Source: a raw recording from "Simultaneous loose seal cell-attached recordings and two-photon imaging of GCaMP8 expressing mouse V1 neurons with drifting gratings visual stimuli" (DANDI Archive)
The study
The authors test how quickly and sensitively green calcium sensors (jGCaMP8s/m/f, jGCaMP7f, XCaMP-Gf) report action potentials, by two-photon imaging of layer 2/3 neurons in mouse primary visual cortex while a loose-seal pipette records one neuron in the field.

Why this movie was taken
It is one of many such recordings, not chosen for its content. Lightly anaesthetised male mouse, AAV-expressed jGCaMP8f (brighter when calcium rises) in cell bodies and neuropil, logged depth 143 µm. Top: fluorescence, fixed contrast, gamma 0.7. Bottom: same field, dF/F against each pixel's 25th percentile in the clip, smoothed, dim pixels damped, -8.3% (black) to +77.2% (white). The recorded pyramidal neuron is about 46% from left, 16% from top of each panel. Pixels 0.42 µm. 243 frames, 0 to 59.52 s, about 0.25 s each (30 raw frames at 122 Hz averaged, so single-spike timing is blurred). The authors corrected motion; bleaching is uncorrected. Full-field gratings (1 Hz, 0.05 cycles/degree) drift for 2 s every 4 s from 1.7 s: 315, 90, 45, 45, 225, 90, 270, 315, 315, 225, 135, 315, 270, 180, 45° (last cut by clip end).

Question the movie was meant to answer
Does fluorescence change in the recorded neuron, other cells or neuropil, when, and is any change related to the gratings or to the neuron's firing?

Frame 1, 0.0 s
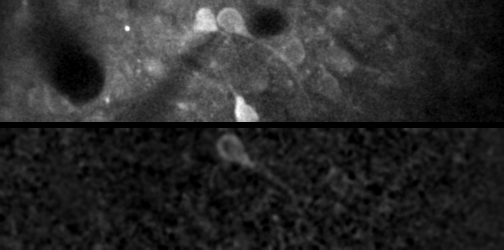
Layer 2/3 of mouse visual cortex is at work here: pyramidal neurons and other cells sit in a mesh of axons and dendrites, fed by blood vessels that appear as dark, unlabelled lumens. When a neuron spikes, voltage-gated channels admit calcium to its soma and dendrites. jGCaMP8f binds it and brightens, then dims as pumps and buffers clear the calcium. The gratings will test which cells respond to particular directions, while the pipette provides the spike record for one neuron.

Before any grating, that neuron is already firing: the pipette logs about seven spikes at 0.0 s. Its soma shows a modest dF/F rise, about 15%, as a ring around a darker centre, as expected if the sensor is mostly kept out of the nucleus. The rise continues into a tapering process, probably a dendrite, so it follows the cell's own shape. With no stimulus on, this burst is spontaneous.

The two brighter somata nearby show no matching rise. They are bright but near their baselines, so their brightness probably reflects heavy expression or high resting calcium. The neuropil shows only noise-like speckle, with no coordinated activity yet.

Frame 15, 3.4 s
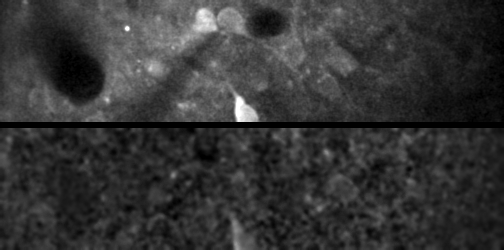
The recorded neuron completes one spontaneous burst and fires another before the first grating can act. Its calcium peaks at 0.2 s, with a mean somatic dF/F of about 36%, then falls to 11% by 0.5 s and to baseline by about 1.2 s. A second transient is already rising at 1.5 s, peaks near 26% in the soma and base of its process at 1.7 s, and has mostly cleared by 2.2 s. The pipette logs four spikes at 1.5 to 1.7 s. Because the rise starts before the 315° grating comes on at 1.7 s, this is not an onset response, and the cell does not stay active during the stimulus. A soma in the lower-left corner also flashes at 0.2 s, and a short neurite further right at 1.7 s, both without visual input.

Once the 315° grating runs, calcium rises in the bright neuron at the field's lower edge. By 2.2 s its soma and tapering process brighten together, and they stay raised, though unevenly, to 3.4 s. That timing fits visually driven spiking, but one presentation cannot separate it from spontaneous activity.

Surrounding neuropil climbs diffusely from about 2.0 s, probably visually driven axons and dendrites. One punctum flashes at 2.7 s, perhaps a bouton or spine.

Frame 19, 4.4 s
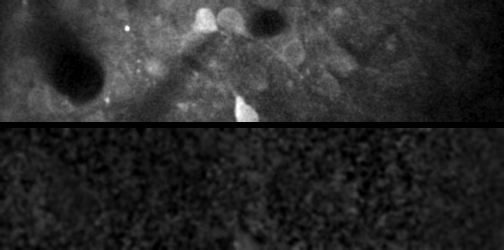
Activity winds down as the 315° grating ends at about 3.7 s. The neuron at the lower edge reaches its highest calcium of this trial at 3.7 s, about 25% in soma and process, then dims through 3.9 and 4.2 s to only a faint residue at 4.4 s. This probably reflects reduced firing while pumps and buffers clear calcium, and it strengthens the case for a visual response, though one trial cannot prove tuning. A weaker ring-like rise in a soma on the right fades over the same period. The diffuse neuropil signal also peaks at 3.7 s and collapses within about a quarter of a second, so the shared input seems to stop with the stimulus.

At 3.7 s, two puncta near that soma and a short neurite farther right flash, and the puncta are gone by 3.9 s. One of them is the punctum that flashed at 2.7 s. Such compact signals suggest boutons or spines activated locally, without strong somatic firing nearby. A weaker punctum appears close by at 4.2 s.

The recorded neuron stays near baseline, and its bright left-hand partner holds steady throughout.

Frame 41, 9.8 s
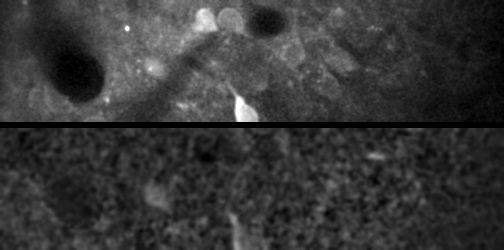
Several structures raise calcium together around the start of the 45° grating at about 9.7 s, but the rise begins before it. Neuropil lifts from 9.1 s, the lower-edge neuron's dendrite brightens at 9.3 s and its soma follows at 9.6 s. A soma across the dark vessel band to its left is up at 9.1 s, sags by 9.6 s and is up again at 9.8 s. Visual input reaches mouse V1 no sooner than some tens of milliseconds after onset, so this is probably a spontaneous network episode, with the grating's drive perhaps added at 9.8 s, when neuropil and a short neurite far to the right brighten further. A slight focus shift cannot be excluded, but the bright left paired soma holds steady.

The preceding 90° grating evoked little: a weak rise in the lower-edge neuron, about 10% near 6.9 s, against about 25% during 315°. That hints at direction preference, on one trial each. Two or three somata rise faintly after it ended.

One punctum beside the vessel band is active around 5.4 s and again at 8.9 to 9.1 s, both between gratings, suggesting a spontaneously active bouton or spine. The recorded neuron shows no clear transient.

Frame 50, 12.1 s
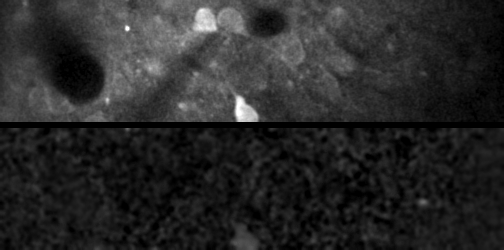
Two neurons respond during the 45° grating, each in two bouts. The lower-edge neuron's calcium falls to about 10% by 10.3 s, climbs again through soma and dendrite to about 27% by 10.8 s, holds to 11.6 s, and is fading at 12.1 s, after the stimulus ended near 11.7 s. A soma in the upper right brightens at 10.1 to 10.3 s, dips, peaks again at 11.1 s, and is near baseline by 12.1 s. Spacings of about 1 s could reflect the 1 Hz drift, but two peaks each are too few to show it, and the lower-edge cell's first peak preceded the grating.

The soma across the vessel band returns to baseline by 10.6 s, which fits a brief burst, since jGCaMP8f is fast enough to follow one. A soma cut by the lower-left edge flashes at 10.8 s and more weakly at 11.8 s; the field does not slide sideways, so brief firing is likelier than movement.

Isolated puncta and a short neurite flash at different times, consistent with local synaptic activity. Diffuse neuropil signal peaks at about 10 s, early in the grating, and sinks back by 12.1 s, as expected of visually driven input. The recorded neuron shows no clear transient.

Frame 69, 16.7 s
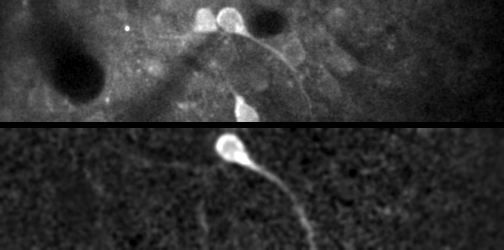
The recorded neuron fires a strong burst between gratings. It is at baseline at 16.2 s, and by 16.7 s calcium fills its soma and long, curving dendrite, with dF/F near the display limit around the dim nucleus and at the dendrite's base. The pipette logs about nine spikes at 16.5 to 16.7 s, so this rise reports its own firing. Fine neurites to its left brighten too and may be its own branches. The burst starts about 0.8 s after the 45° grating ended and before the next, so it is probably spontaneous, though a delayed off response is possible.

A soma cut by the upper field edge near the large vessel also fires between gratings, at 12.3 to 12.5 s, and has cleared by 13.0 s.

The repeated 45° grating drives the upper-right soma much more strongly than before. It rises by 14.0 s, about 0.3 s after onset, peaks near the display limit at 14.5 s and has nearly recovered by 15.2 s, while the grating is still on. A second response to 45° strengthens the case for visual drive. The lower-edge neuron stays near baseline throughout, weakening the earlier case for a reliable 45° response there. A short neurite flashes at 16.0 s, again between gratings.

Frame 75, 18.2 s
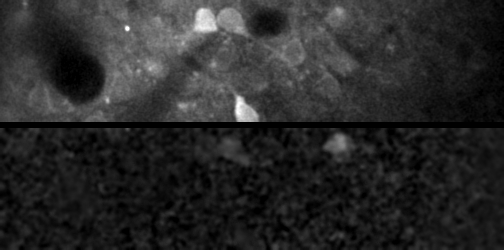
The recorded neuron keeps firing and then clears its calcium, unevenly in place and time. The pipette logs about seven more spikes at 16.9 to 17.2 s, which explains why the soma and the base of its dendrite stay high to 17.2 s. The long dendrite fades sooner, losing about half its distal signal by 17.2 s and nearly all by 17.5 s, as expected where a large membrane area serves little volume. With firing over, the soma falls sharply by 17.5 s and leaves a faint residue at 18.2 s. The dim centre fills in as the ring fades, and by 17.5 s it outlasts the ring, which suggests a slower nuclear signal. All these spikes precede the 225° grating, which starts at about 17.7 s.

An upper-right soma, probably the one seen at 14.3 s, fires twice. It brightens abruptly at 17.2 s, is near baseline by 17.7 s, then peaks again at 18.0 s with a fine process before halving by 18.2 s. The second transient, about 0.3 s after onset, could be a visual response, but the first came before the grating, which weakens the earlier case for stimulus locking. Short neurites flash at 17.5 and 17.7 s, while the lower-edge neuron and neuropil stay quiet.

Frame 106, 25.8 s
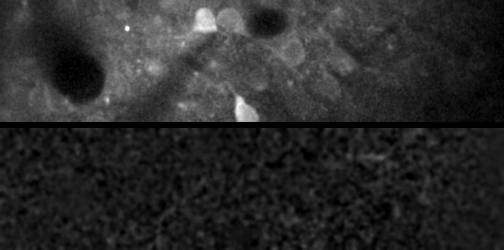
The upper-right soma gives its strongest response so far during the 225° grating, which runs to about 19.7 s. From its half-decayed level at 18.2 s its calcium surges to the dF/F limit at 18.4 and 18.7 s, spreading into a thin process at one side, sags to about 31% by 19.2 s, rises again to about 47% at 19.4 s and is close to baseline by 19.9 s. Repeated bursts confined to the stimulus support 225° drive, although its earlier pre-grating transient shows it also fires spontaneously. The two main peaks are roughly one drift cycle apart, which could be modulation by the 1 Hz grating.

A soma cut by the lower-left edge joins in, rising by 18.9 s, near the dF/F limit at 19.2 to 19.4 s and down by 19.9 s, probably a strong burst. A punctum near the vessel band flashes at 19.2 to 19.4 s.

The recorded neuron clears its residue by about 19.4 s and fires no more. The second 90° grating recruits no clear somatic burst, only a brief weak lift in the upper-right soma near 22.4 s and a modest neuropil rise, as in the weak first trial. A neurite at right is faint at 24.6 s and peaks at 25.6 s, before the 270° onset, so it is probably spontaneously active.

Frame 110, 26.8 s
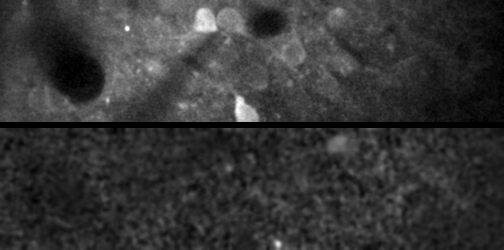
The upper-right soma, probably the cell active at 14.3 and 18.0 s, fires early in the 270° grating, which began at about 25.7 s. It is at baseline through 26.1 s, then its calcium rises as a ring at 26.3 s, peaks strongly at 26.6 s and falls sharply by 26.8 s. That course suggests a short burst rather than sustained firing. The ring gives way to an evenly filled soma, probably because the nuclear signal lags the cytoplasm, although a small focus shift could contribute. Rises within about 0.3 to 0.9 s of onset for 45°, 225° and now 270° strengthen the case for visual drive with broad tuning, but its pre-grating transient at 17.2 s still allows spontaneous firing.

The nearby neurite stays active through 26.3 s and fades as the soma peaks, so it is probably driven separately. A punctum beside the lower-edge neuron flashes at 26.8 s, perhaps a bouton or spine, and the neuropil rises weakly. The recorded neuron shows no clear transient.

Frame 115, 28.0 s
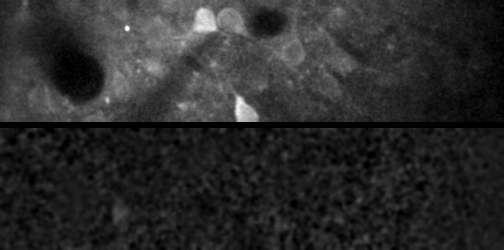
A pyramidal-shaped neuron beside the large vessel probably fires briefly just as the 270° grating ends at about 27.7 s. Its calcium is at baseline at 27.5 s, outlines a teardrop-shaped soma at 27.8 s, slightly stronger at the rim, and has mostly cleared by 28.0 s. So fast a rise and fall suggests one or a few spikes. The surrounding cells keep their outlines, which argues against movement. Whether this is an off response, a late visual response or spontaneous firing cannot be told from one trial.

The upper-right soma keeps clearing calcium, from weak at 27.1 s to baseline by 27.5 s. Its evenly filled fading tail fits the slow nuclear signal suggested earlier. It does not peak again a grating cycle after 26.6 s, so it responded early rather than following the 1 Hz drift.

The punctum by the lower-edge neuron is gone by 27.1 s, and diffuse neuropil signal sinks, consistent with waning input. The recorded neuron shows no clear transient.

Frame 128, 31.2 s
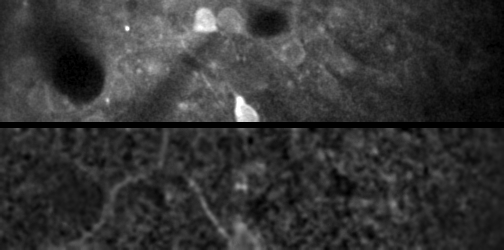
The second 315° grating, which began at about 29.7 s, again raises calcium in the lower-edge neuron. That cell stays quiet through 29.5 s, begins to rise weakly by 30.7 s, and by 31.2 s shows signal in its cytoplasm and a thin process, probably a dendrite. A repeat of its first-trial rise strengthens the case for 315° drive. However, other outlines and the recorded neuron's soma change appearance at 31.2 s, so a focus shift probably helps reveal the process.

The same caution applies to a long, winding neurite curving past the large vessel, which appears only at 31.2 s. It could belong to an active cell outside the plane, but its parent soma cannot be traced.

The pyramidal-shaped cell beside that vessel clears its earlier transient by 28.5 s, then shows another at 30.3 s that is gone by 30.7 s, suggesting a brief burst. A bouton- or spine-like punctum flashes at 30.7 s. Neuropil is lowest before onset and diffusely higher afterward, consistent with visual input. The recorded neuron shows no clear transient.

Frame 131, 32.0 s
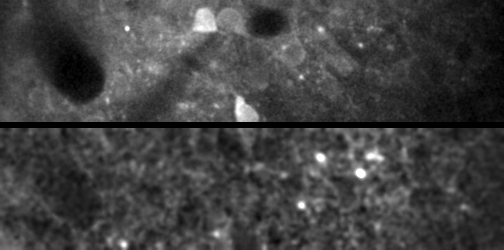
Network calcium surges across the end of the 315° grating at about 31.7 s. Neuropil, already raised at 31.5 s, climbs to its highest level so far, about 17% at 32.0 s against 8 to 9% at its best during earlier gratings. The surge starts as the stimulus ends and outlasts it, so it may be a late or off response, or a spontaneous network event that happened to coincide.

Local signals switch on within it. At 31.7 s a neurite-like patch at right is strongly active and one lower punctum is weakly raised. By 32.0 s a cluster of compact puncta to the right of the lower-edge neuron is near the dF/F limit, with weaker ones elsewhere. They are probably axonal boutons or spines, and their shared timing suggests branches of one axon or synchronous inputs. Some fixed structures soften slightly, so focus may contribute, but it could hardly make single puncta saturate.

The lower-edge neuron fades through 31.5 s to about 9% by 32.0 s, below its surroundings. Its dendrite and the winding neurite vanish by 31.5 s. The soma at the lower-left corner rises at 31.5 s, peaks at 31.7 s and is fading at 32.0 s, suggesting a brief burst. The recorded neuron shows no clear transient and logs no spikes.

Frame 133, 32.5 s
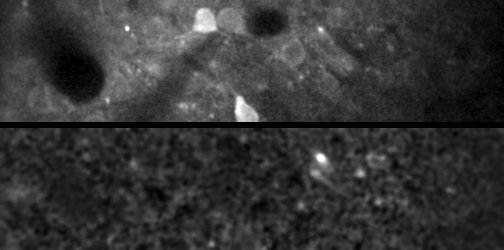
An elongated cell beside the uppermost left punctum of the cluster takes up calcium briefly, with no grating on. At 32.2 s a moderate rise fills its slanting body, and a thin process beyond its far end is active too. By 32.5 s only a weak streak remains near the punctum. That speed suggests a few spikes, and the process is probably a neurite of the same cell. Cell outlines change sharpness, so focus may contribute, but the body stays visible in fluorescence as its dF/F falls, which favours real calcium clearance.

The puncta do not decay together. The uppermost left one grows at 32.2 s and is still strong at 32.5 s, while the others fade steadily. The earlier idea of one shared axon therefore looks less likely for this punctum. It was active before the cell body, so it could be an input or a local dendritic signal.

Diffuse neuropil signal falls, consistent with waning input after the grating. The recorded and lower-edge neurons show no clear transient.

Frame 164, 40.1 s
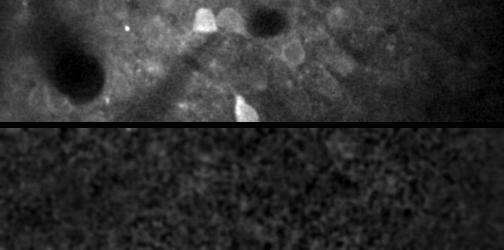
Different neurons take turns: one bursts between gratings, and two respond together to the second 225° grating. A soma cut by the upper field edge, near the large vessel, fires strongly after the network surge, rising at 32.7 s, saturating dF/F at 33.0 s and fading by 34 s. No grating was on when it started, so it is spontaneous or a delayed effect of the surge.

During the third 315° grating no soma bursts and the lower-edge neuron lifts only about 10%, barely more than neuropil, so its 315° drive is unreliable. One punctum flashes repeatedly, at 34.7, 35.4 and 35.7 s. The uppermost left punctum of the earlier cluster flashes again at 36.4 s, about 0.7 s after the grating, now largely alone, supporting an independently driven bouton or spine. That hints at an off response, but two episodes could be coincidence.

The 225° grating, from about 37.7 s, drives the upper-right soma to 44% at 38.4 s, 47% at 39.1 s and 44% at 39.6 s, with only a faint trace by 40.1 s. This repeats its first 225° response. A soma left of the bright pair rises at 38.4 s and more strongly at 39.1 s, in step with it, as shared input would produce. Two puncta flash near the small vessel and neuropil lifts. The recorded neuron shows no clear transient.

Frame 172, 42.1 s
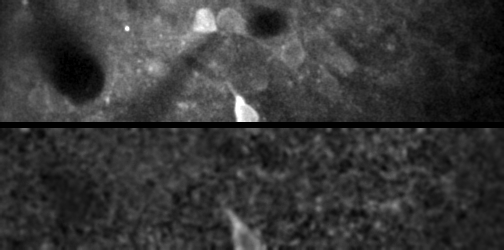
The 135° grating, which starts at about 41.7 s, appears to drive the lower-edge neuron and the local network together. The neuron is at baseline at 41.8 s. By 42.1 s calcium fills its soma around a dimmer nucleus and runs into its tapering dendrite, as expected just after spikes, before the nuclear signal catches up. The neuropil rises with it, with fine patches to the right, probably boutons and dendrites carrying visual input. Outlines change slightly and the dendrite looks sharper, so focus may contribute, but the soma itself brightens around its nucleus, favouring real calcium entry. This is the first 135° presentation, so tuning remains open.

Before onset the tissue is quiet: the upper-right soma's trace is gone by 40.3 s and neuropil is low at 40.8 and 41.1 s. A structure cut by the lower edge near the vessel band flashes at 40.3 s only, from a brief burst or tissue movement. The recorded neuron shows no clear transient.

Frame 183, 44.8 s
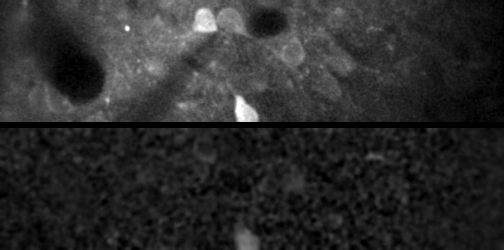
The lower-edge neuron gives its strongest response so far to the 135° grating. Its calcium eases slightly at 42.5 s, then surges by 43.0 s to the dF/F limit in soma and dendrite around a still dimmer nucleus, and stays high through 43.8 s. Repeated spiking probably outpaced clearance. The dip could reflect the 1 Hz drift, but there is no sustained rhythm to confirm it. After the grating ends near 43.7 s, the dendrite and soma clear, leaving an evenly filled body at 44.3 s and a weaker one at 44.8 s, as expected if the nuclear signal lags. Such an ordered course is hard to explain by focus and favours 135° drive, though from one trial.

The pipette logs a single spike from the recorded neuron at 43.0 s, its only one during a grating so far. Its soma lifts by no more than about 5%, less than the surrounding neuropil, so one spike cannot be read from fluorescence at this averaging.

A pyramidal-shaped cell right of the smaller vessel flashes at 44.3 s in its soma and a thin apical process, leaving only a trace by 44.8 s. It probably fired a short burst, either spontaneously or as an off response. A punctum beside the vessel band flashes with it. Neuropil subsides by 44.8 s.

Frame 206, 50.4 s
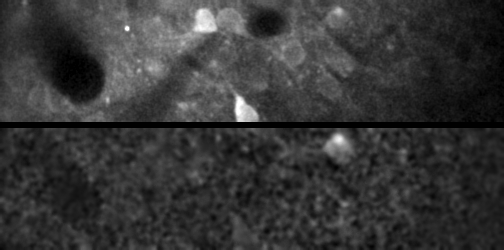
The lower-edge neuron answers the fourth 315° grating (about 45.7 to 47.7 s), but late. Its calcium clears to baseline by 46.7 s, starts to rise at 47.5 s and by 47.7 s fills its dendrite and the soma around a dimmer nucleus, implying recent spikes. An evenly filled residue remains at 48.5 s and is nearly gone by 49.4 s. Because the rise starts just before the grating ends, it is not an off response at onset, and with the rises in the first two trials it revives the case for 315° drive, though the response is small, late or absent from trial to trial. Neuropil and the short neurite active at 44.8 s brighten with it, consistent with shared input. Two small structures at the far right lift too, one weakly from 46.7 s and one at 47.2 to 47.5 s.

The upper-right soma stays silent through this 315° grating, as in earlier trials. At 50.4 s, about 0.7 s into the second 270° grating, it fires strongly, having begun to rise at 50.2 s, brightest at one pole, perhaps nucleus-free cytoplasm or a dendrite base. It also peaked early in the first trial, strengthening 270° drive. Neuropil rises around the unlabelled vessel; the recorded neuron shows no clear transient.

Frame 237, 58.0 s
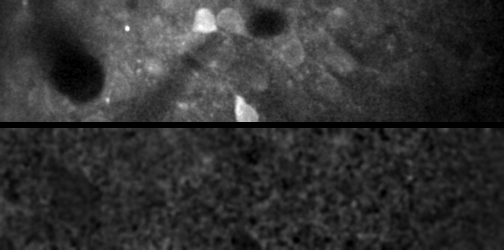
The upper-right soma fires twice during the second 270° grating, which ends at about 51.7 s. Its calcium peaks at 50.7 s, about 65%, falls to about 25% from 50.9 to 51.4 s, rises again to 37% at 51.7 s and is at baseline by 52.4 s. The second rise, one drift cycle after the first, shows renewed spiking and could be modulation by the 1 Hz grating, although the first 270° trial gave a single peak. Two trials now support 270° drive. The lower-edge neuron also rises weakly, to about 22% at 51.4 s, and clears by 52.9 s. A streak along the small vessel at 51.6 s could be an active neurite or movement of the vessel edge.

The first 180° grating evokes the strongest neuropil response to any grating onset so far, about 12% at 54.1 s, 0.4 s after onset, with scattered puncta but no strong somatic burst; only a soma cut by the lower-left edge lifts weakly. That is consistent with broad synaptic input that drives few of these cells to fire. It has faded by 55.6 s. Short neurites on the right flash at 56.8 s, between gratings, so they are probably spontaneously active. By 58.0 s, about 0.3 s into the final 45° grating, the upper-right soma shows at most a weak lift. The recorded neuron shows no clear transient.

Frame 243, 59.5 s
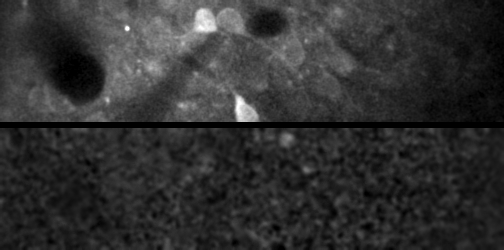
The final 45° grating, on since about 57.7 s, drives the neuropil more than the somata. Diffuse signal climbs to about 10% at 58.5 s with fine puncta on the right, and declines gradually to about 4% by 59.5 s. That is a clear visual response of axons and dendrites, as reported for layer 2/3 neuropil, which follows gratings more reliably than nearby somata, especially under light anaesthesia (PMC5519560). The upper-right soma lifts weakly from 58.0 s, peaks at about 25% at 59.0 s and fades by 59.5 s. It is later and weaker than in both earlier 45° trials, though not far below the first, so the cell responds to 45° every time but variably. The lower-edge neuron stays within about 10% of baseline, no more than neuropil, making its rise in the first 45° trial poor evidence for 45° tuning.

A punctum near a pale soma right of the small vessel flashes at 59.3 s and is fading at 59.5 s, probably a bouton or spine acting locally. A patch at that vessel's edge appears at 58.3 s and again from 59.3 s; it could be a neurite or vessel-wall movement.

The recorded neuron shows no transient and logs no spikes here. All its bursts in this clip began outside gratings, so there is no evidence of reliable grating drive.

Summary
Layer 2/3 neurons fire when synaptic input depolarises them. Spikes admit calcium to soma and dendrites, jGCaMP8f brightens, and pumps and buffers clear the calcium. Somatic activity here is sparse, brief and mostly cell-specific. The recorded neuron has three transients, peaking at 0.2, 1.7 and 16.7-17.2 s; the last fills its soma and long dendrite. An upper-right soma fires most often: at 10.1-11.1, 14.0-14.8, 17.2, 18.0-19.7 (its strongest), 26.6, 38.4-39.6, 50.4-51.7 and weakly at 59.0 s. The lower-edge neuron responds most strongly during 135° (42.1-43.8 s) and less reliably during 315°. Other somata burst once or twice, notably one at the lower-left edge (18.9-19.7 s), one at the upper edge (12.3-12.5 and 32.7-33.7 s) and one left of the bright pair (38.4-39.1 s). Neuropil rises in most gratings and surges highest at 31.7-32.2 s, across the end of a 315° grating, with a cluster of saturated puncta. Puncta and short neurites flash both during and between gratings. The field does not drift sideways; slight focus changes cannot be excluded, so weak signals remain uncertain.

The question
Yes, fluorescence changes in the recorded neuron, other somata and neuropil. The recorded neuron's changes follow its own firing: the pipette logs bursts at 0.0 s (7 spikes), 1.5-1.7 s (4) and 16.5-17.2 s (16), and each matches a transient. A single spike at 43.0 s leaves no rise that can be told from neuropil. Every burst starts outside a grating, the second just before onset, so this clip shows no grating drive of that cell. The upper-right soma is stimulus-related: it rises in all presentations of 45°, 225° and 270° (three, two and two) but little in the others, although it also fired before one grating (17.2 s). The lower-edge neuron's 135° response favours visual drive, on one trial. Neuropil rises by more than about 2% dF/F in 11 of 15 gratings, consistent with its reported reliability (PMC5519560).

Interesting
1. The two responsive neurons seem to prefer different axes: the lower-edge cell 135° and unreliably 315°, the upper-right cell 45°, 225° and 270°. In some trials the upper-right cell peaks about 1 s apart (10.3 and 11.1, 18.4-18.7 and 19.4, 50.7 and 51.7 s), which might be modulation by the 1 Hz drift; other trials lack it. Confidence is moderate for the upper-right cell's tuning and low for the rest, since trials are few and 135° was shown once. Many randomised trials would test this.

2. Calcium handling seems to differ between compartments. The recorded neuron's dendrite dims while its soma stays high (17.0-17.5 s), and dim nuclei fill in and outlast the cytoplasm (17.2-18.0 and 43.0-44.8 s). This could reflect surface-to-volume ratio and slow nuclear entry. jGCaMP8f decay itself slows after many spikes (PMC12045362), so part may be the sensor. Confidence is moderate. Faster volumetric imaging with a nucleus-targeted sensor would test it.

3. One punctum flashes after two of four 315° gratings (32.0-32.7 and 36.4 s), the first time within the neuropil surge and before a neighbouring elongated cell. It could be a bouton carrying an off signal or a local dendritic event. Confidence is low. Repeated 315° trials, sparse labelling and a glutamate sensor would help separate these.

